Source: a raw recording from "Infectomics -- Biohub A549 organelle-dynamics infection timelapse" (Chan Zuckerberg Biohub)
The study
Live human A549 lung adenocarcinoma cells carrying fluorescent reporters were imaged in 3D over time on Mantis, a correlative label-free and light-sheet microscope, in three conditions: uninfected (well B2), dengue virus at MOI 5 (B3) and Zika virus at MOI 5 (B4), with 81 fields per condition.

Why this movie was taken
It is one field of the Zika well, part of a collection made to record cell and organelle dynamics with and without infection; it was not chosen for what it shows. Left panel: fluorescence, green = CAAX-mScarlet (plasma membrane), magenta = H2B-IFP (nucleus). Right panel: label-free phase of the same field, one plane. No channel reports which cells are infected. 11 frames, 120 min apart, from 5 h to 25 h after infection (taking the archive's 'hours post perturbation' as the first frame); 0.260 µm per pixel. Fluorescence is a projection that may not span the cells' whole depth, shown with gamma 0.7 and fixed contrast; the brightest parts can saturate. No correction for bleaching, drift or focus. Fields of one well can overlap, so they are not independent replicates.

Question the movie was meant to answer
What, if anything, changes in the shape, membrane, nuclei, number and position of cells in a Zika-exposed culture between 5 h and 25 h, and when?

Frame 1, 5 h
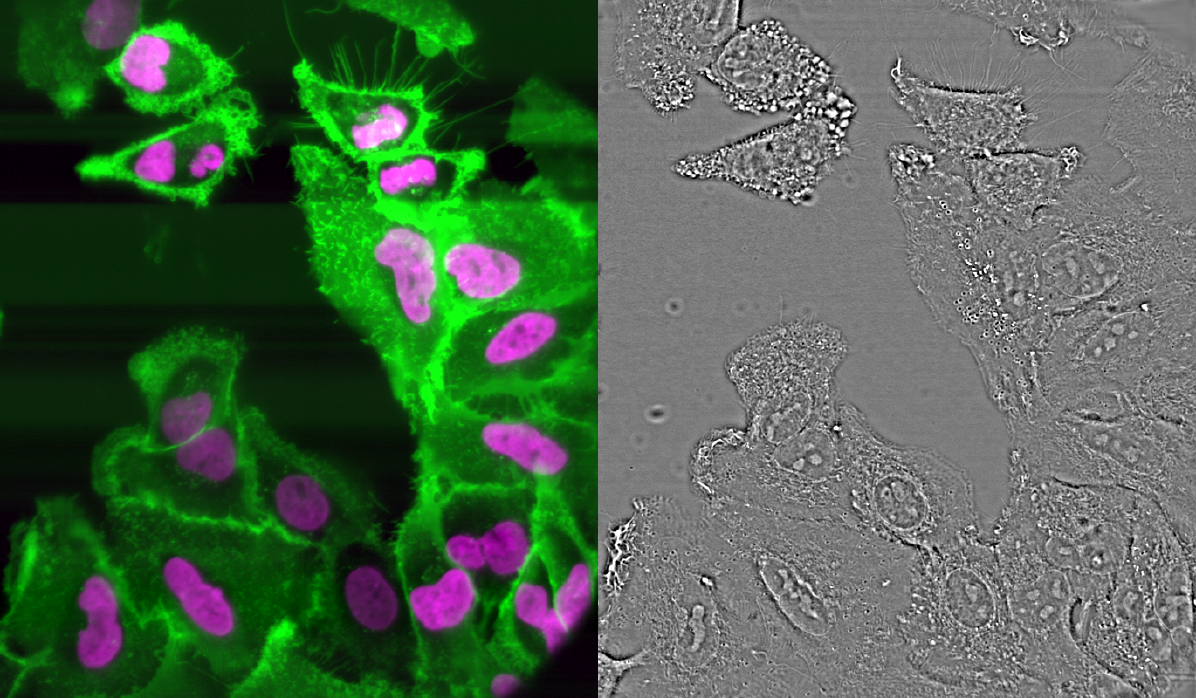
A549 cells are lung carcinoma cells that spread as an epithelial-like sheet, crawl with actin-driven edges, and round up to divide. CAAX-mScarlet, lipid-anchored in the plasma membrane, reports cell outline and protrusions; H2B-IFP reports chromatin. In other work, Zika virus enters by endocytosis, copies its RNA on remodelled ER, and can cause vacuolation and death in A549 cells, often after a day or more. At MOI 5 most cells should receive virus, but nothing here identifies infected cells, so this field alone cannot assign a change to Zika.

At 5 h, probably early in replication, most cells are still adherent and spread around a cell-free gap. Their membranes meet along continuous borders, short microvillus-like projections cover one large cell at the edge, and phase shows nucleoli within smooth-edged nuclei. The culture is already uneven: two compact upper cells carry clustered blebs, one with a second, ring-like chromatin body, suggesting stress or a faulty earlier division. Two neighbours beside the gap have bright, bar-shaped, roughly parallel chromatin and may be newly divided daughters; the upper one's long thin fibres are probably retraction fibres or filopodia. These features could all exist without infection, so they are the baseline.

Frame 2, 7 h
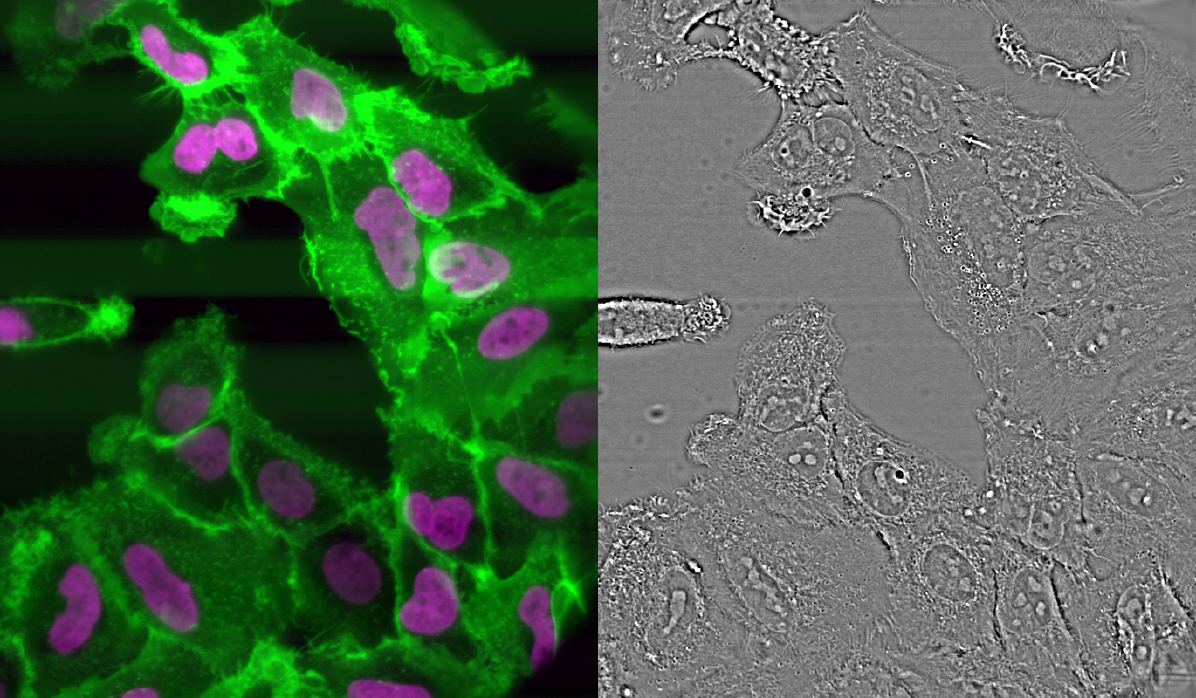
The two likely daughters beside the gap are leaving mitosis and re-spreading, which supports the earlier reading. Their chromatin bars, each roughly 100-130 µm² at 5 h, have become rounder interphase nuclei of about 180 µm², with nucleoli visible in phase, while neighbouring nuclei kept their size. All nuclei in the field look dimmer by a similar factor, so dimming alone is not evidence of decondensation. The long fibres around the upper one are gone, and its broad, flat body now touches the cells above the gap. Chromatin decondensation and renewed integrin adhesion with actin-driven spreading would explain this.

The two compact upper cells have probably spread too, if their identities hold across 2 h. The lower now contains two smooth, apposed nuclei of similar size and extends a ruffled lamella into the gap. That weakens the stress reading: blebbing was probably transient, and the ring-like chromatin was probably a re-forming nucleus. Whether the cell is binucleate or still dividing is unclear.

A spindle-shaped cell with a ruffled tip has crawled in from the side, while the lower cells barely moved. No cell visibly dies, and nothing here needs Zika to explain it.

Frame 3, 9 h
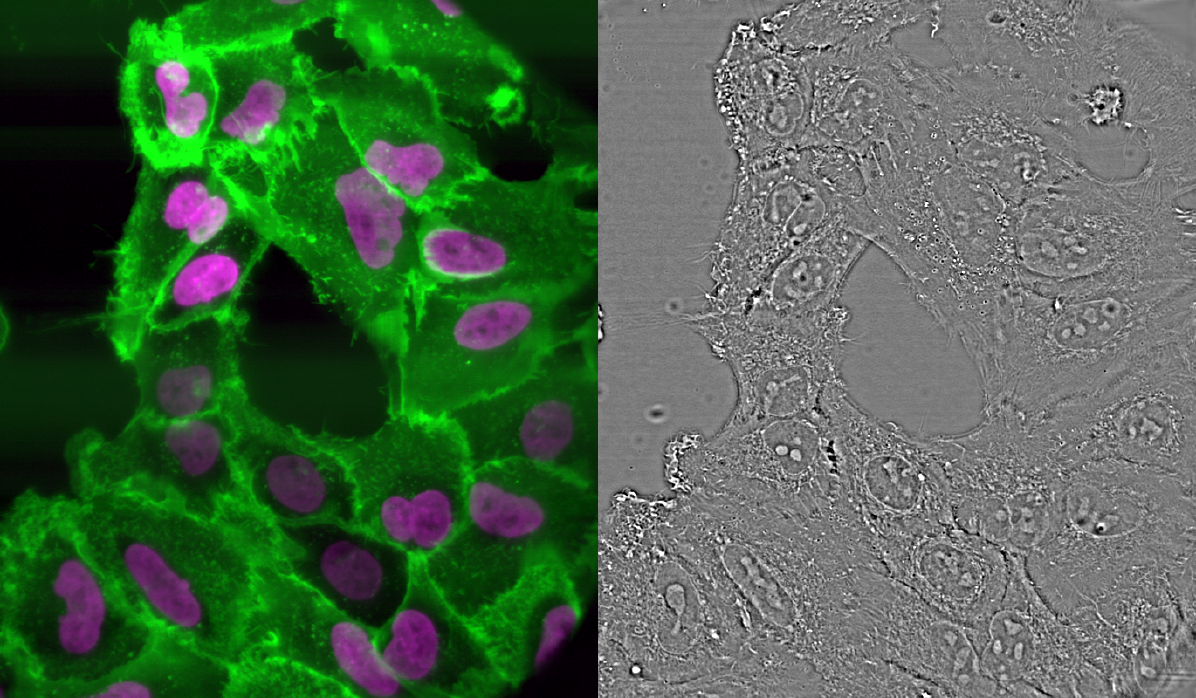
The culture is closing its gap by collective crawling. The upper cells have advanced and met two faint-nucleus cells that stood at the gap's lower margin from the start, so a bridge of cells now separates a small enclosed hole of about 1,200 µm² from the open space outside. Actin-driven protrusion followed by new cell-cell adhesion would explain this: the ruffled lamella of the two-nucleus cell is gone, and CAAX-mScarlet now marks borders between neighbours there. The hole's smooth, concave edges suggest tension, perhaps from actin cables, which are not labelled. The two presumed daughters sit apart within the upper sheet, as flat interphase cells.

The two-nucleus cell, if correctly followed, still holds closely overlapping chromatin bodies with no clear membrane between them, favouring a binucleate cell or a lobed nucleus over unfinished division. A single bright nucleus has appeared below it; the spindle-shaped cell may have crawled in, but a 2 h step cannot prove that.

At the upper right, the ruffled edge has given way to a compact membrane clump without H2B, probably a collapsed ruffle or fragment rather than a whole dying cell. Active migration and intact nuclei show no clear Zika damage.

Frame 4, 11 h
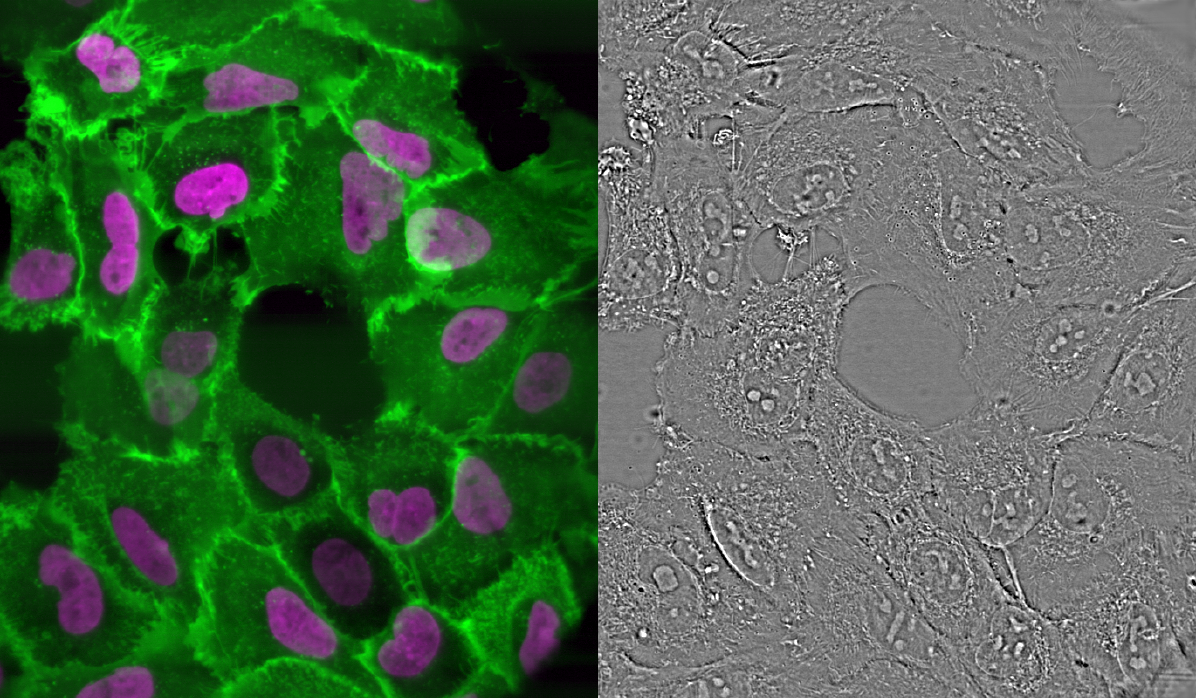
The sheet is still rearranging by migration, with neighbours exchanging as well as edges advancing. The cell with the bright single nucleus has probably moved up past the two-nucleus cell and spread broadly. Below it a small gap has opened, crossed by thin CAAX-mScarlet strands and a membrane clump, probably retraction fibres and remnants left as contacts pulled apart. The older hole is slightly smaller and rounder, consistent with crawling plus edge tension. Another cell has joined from the open side.

The two-nucleus cell has stretched lengthwise, and its chromatin bodies now lie end to end with a narrow waist. No membrane separates them, which supports a lobed nucleus or two touching nuclei. The bright nucleus carries a small bud, a nuclear irregularity that also occurs in uninfected cancer cells.

The compact upper-left cell has lost its intense membrane rim and flattened, so its rounding was reversible. The two faint-nucleus cells in the bridge had a clear border until 9 h; their nuclei now touch and the border is hard to see, so the cells probably overlap as they shift past each other. The presumed daughters remain separate in the upper sheet. No cell visibly dies, and no change points specifically to Zika.

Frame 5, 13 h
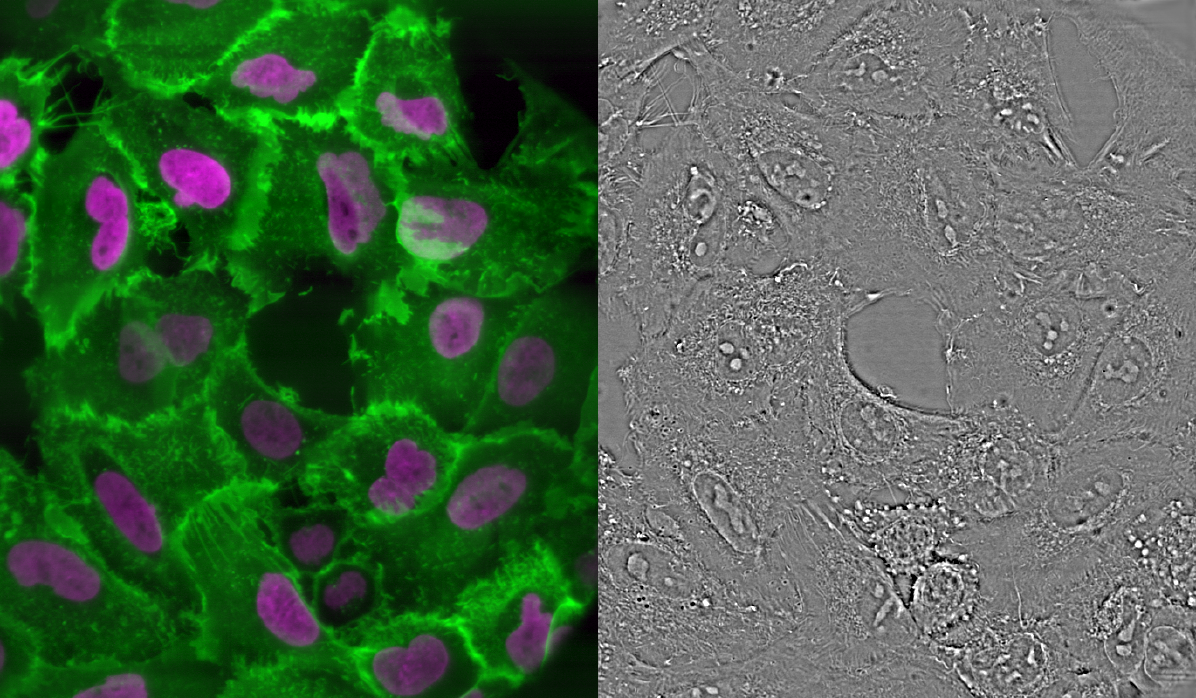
A cell low in the sheet has probably divided. At 11 h it held one round, smooth nucleus; now two smaller nuclei sit in its place, in two compact, rounded cells with a dark membrane signal that phase shows as thick and granular. Daughters that have not yet respread would look like this, and mitosis fits within 2 h. Two shrinking, dying cells are less likely, since neither nucleus looks condensed or fragmented, and their respreading would settle it.

The older hole has lost about a quarter of its area, and the small gap above it is partly closed. At the upper left, retraction fibres span a new gap beside a cell with a bright, lobed nucleus, probably the formerly compact cell pulling away. The two-nucleus cell keeps its waist.

The two faint nuclei in the bridge have slid to lie side by side with no membrane visible between them. A border separated these cells until 9 h, and one nucleus still carries its own pair of round nucleoli, so they are probably overlapping neighbours rather than one binucleate cell. Nothing points specifically to Zika.

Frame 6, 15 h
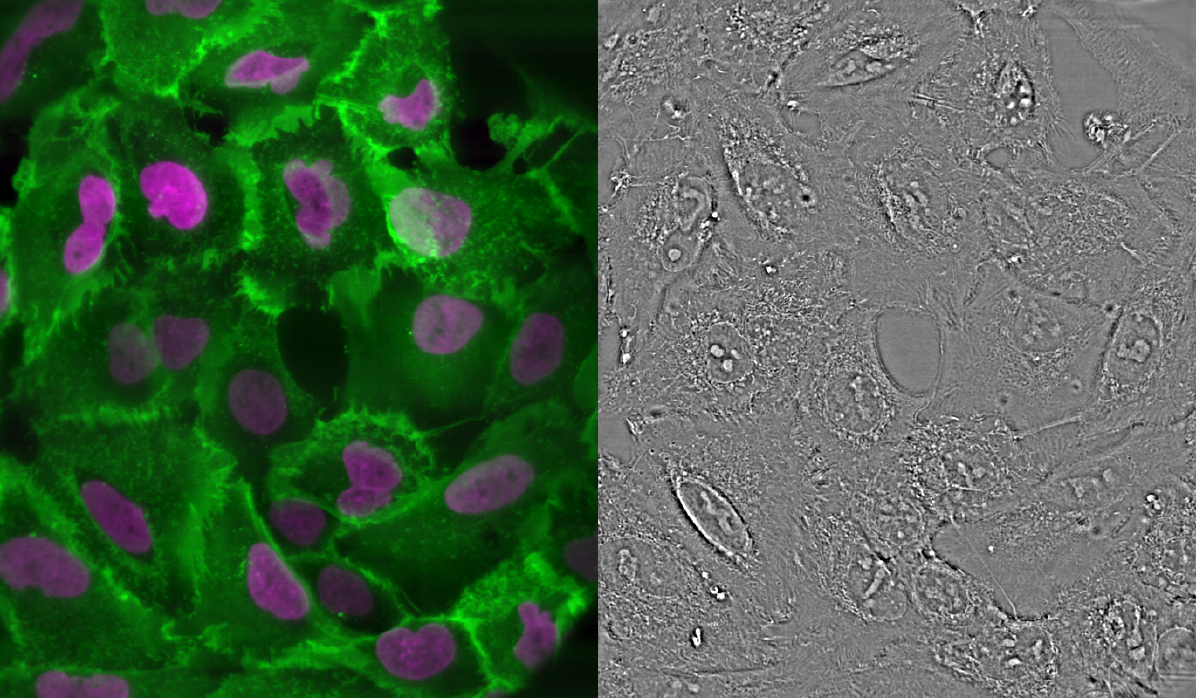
The likely division low in the sheet is now well supported, because both small cells have flattened and respread. Their nuclei are larger and smooth, CAAX-mScarlet is no longer sparse around them, and phase has lost the thick, granular bodies. Dying cells would not be expected to recover like this, so some cells here can still complete mitosis.

Crawling continues to seal the sheet. The older hole has roughly halved in area, from about 780 to 380 µm², the small gap above it has closed, and the upper-left gap has filled after its retraction fibres disappeared. The bright, lobed nucleus beside that gap is no longer there; its cell has probably migrated out of view.

Nuclear shape is starting to change in the upper sheet. A large nucleus there has curved around a lobed edge, and the presumed daughters' nuclei have become more angular, though each keeps uncondensed chromatin. In the two-nucleus cell the waist is narrower, perhaps from nuclear bending or squeezing, and its lobes still touch. The faint pair in the bridge still overlaps.

A blebbed membrane clump without H2B now sits in the upper-right gap, probably a shed fragment or debris. Nothing points specifically to Zika.

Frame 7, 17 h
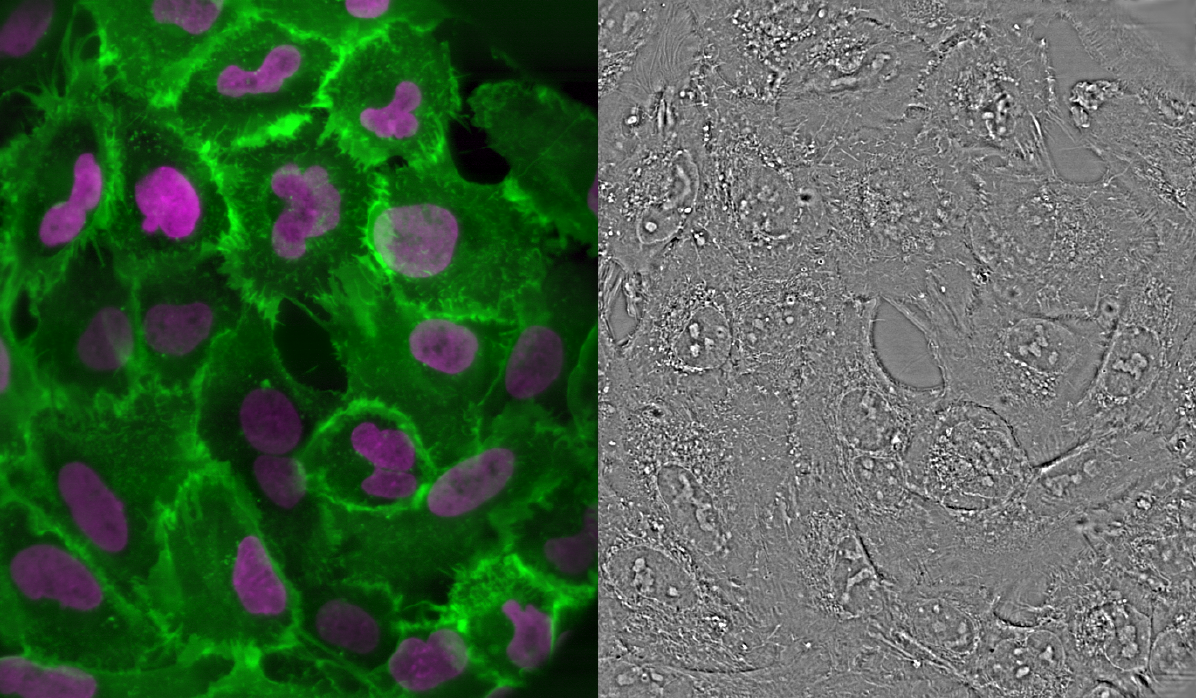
Several nuclei in the upper sheet are bending around one-sided hollows. One H2B outline has become a deep C with lobes, two above it, those of the presumed daughters from 5 h, have become bent and waisted, and the bright budded nucleus has a sharper notch. In other work, the compartment Zika builds from remodelled ER beside the nucleus distorts it into a concave bean, in most infected cells by 24 h [PMC8699624], so this fits infection, but crowding, migration forces or tumour-cell irregularity would also do it. The chromatin is neither condensed nor fragmented.

The faint paired nuclei below the budded one again have a CAAX-mScarlet border between them, as they did at 5-9 h, so two neighbours that had overlapped have slid apart.

The likely later daughters low in the sheet have moved apart as they migrate, from about 20 to 40 µm. Just beside them, a cell with a lobed nucleus has a rounder outline, but its uncondensed chromatin argues against mitosis.

A broad, flat cell now fills much of the upper-right gap, while the central hole has skewed into a spindle and its closure has slowed, suggesting neighbours are pulling on it unevenly.

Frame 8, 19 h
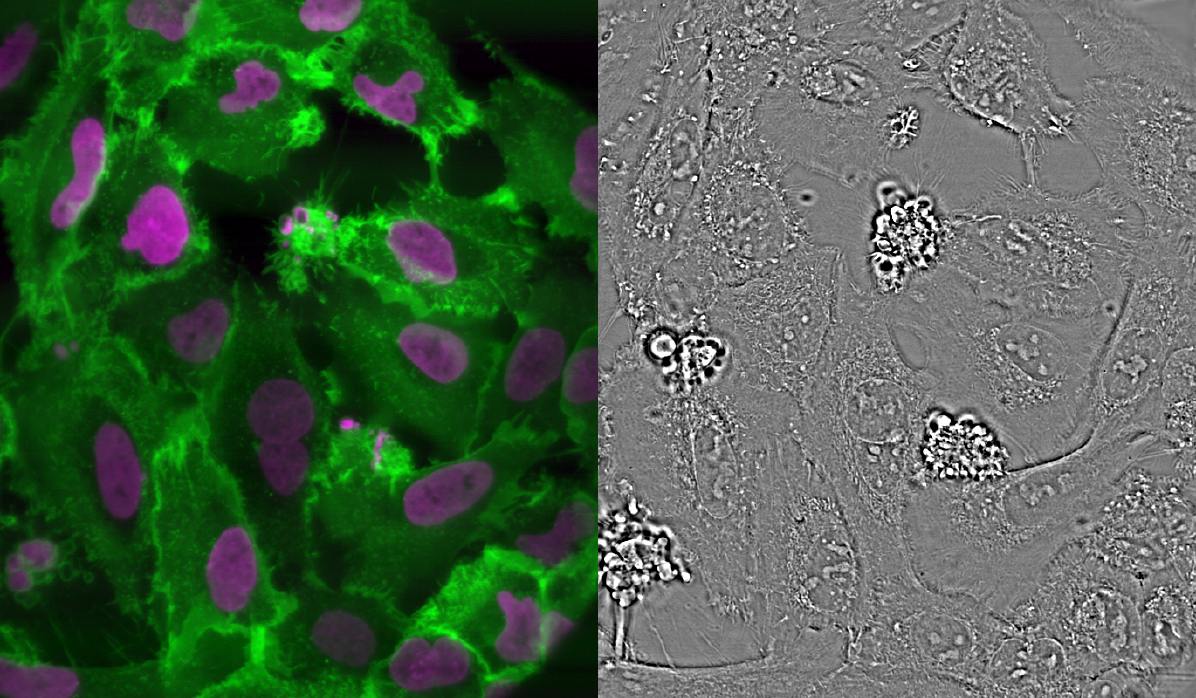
Cell death has begun: four cells collapsed between 17 and 19 h, the first clear deaths here. The cell with the C-shaped nucleus and the rounded one with the lobed nucleus are now blebbed remnants with H2B in small, bright fragments or rings. One of the paired cells at the left and a lower-left cell have also become granular, blebbed clusters in phase, with H2B reduced to small bodies. Shrinkage, blebbing and nuclear fragmentation together suggest caspase-driven apoptosis, though no caspase is labelled.

The 17 h rounding was probably early detachment. Nuclear bending did not reliably predict death: two victims had smooth nuclei, while the budded and waisted nuclei survive. Detachment tore a new gap around the central remnant, leaving thin fibres, yet neighbours have nearly covered the older hole.

Four deaths in one interval after none before fits Zika-induced killing, perhaps beginning as replication peaks. Three uninfected fields of the same experiment show no such blebbed remnant at this age, which makes general phototoxicity less likely, but without an infection marker a stress particular to this well remains possible.

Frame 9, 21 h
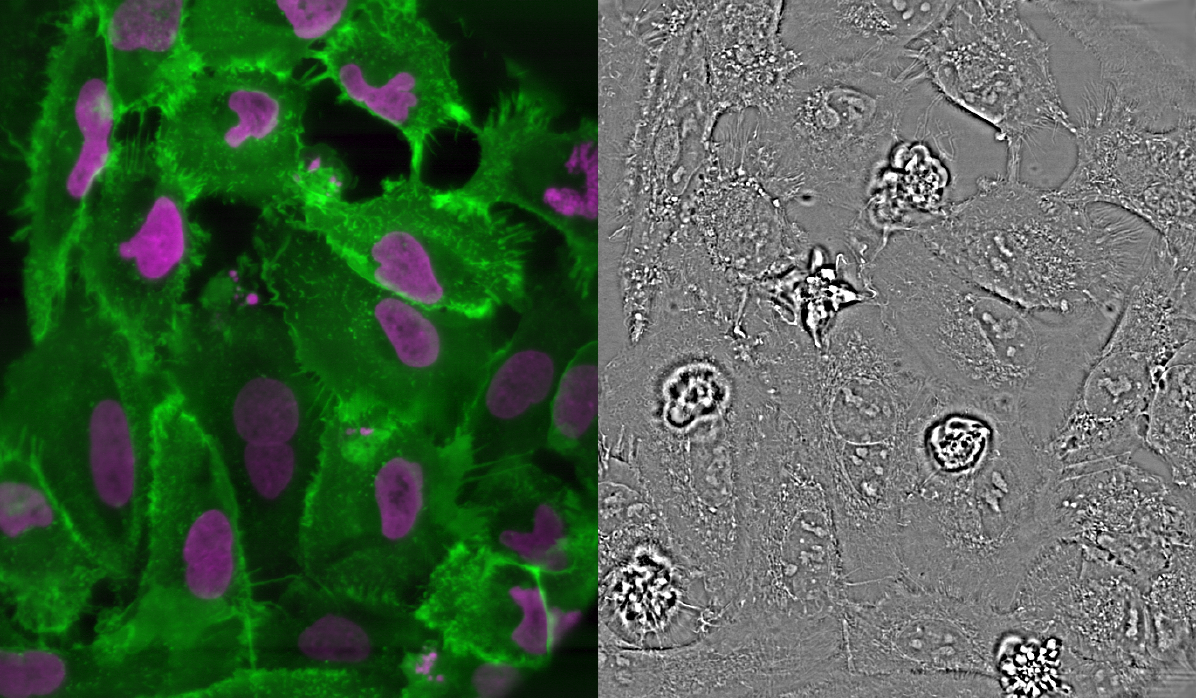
Death continues alongside repair. The surviving paired cell at the left has probably died: its smooth nucleus is replaced by small H2B fragments beside a shrunken, spiky body in phase. A lower-right cell has probably died too, leaving a granular cluster with fragmented H2B, although a nucleus nearby makes its identity less certain. With the earlier four, that makes about six deaths since 17 h.

The older remnants are breaking down. Two have changed from loose clusters of blebs to compact, smoother-rimmed bodies, and H2B there is fainter or lost, as expected if apoptotic bodies progress to secondary necrosis or are engulfed, which the frames cannot distinguish. The central remnant has probably shifted up to the next gap.

Survivors spread into vacated space, sealing the older hole and narrowing the central gap. One previously oval nucleus there is now notched, yet the budded, waisted and two-lobed nuclei persist, so nuclear shape still predicts death poorly. Continuing death remains compatible with Zika but does not prove it.

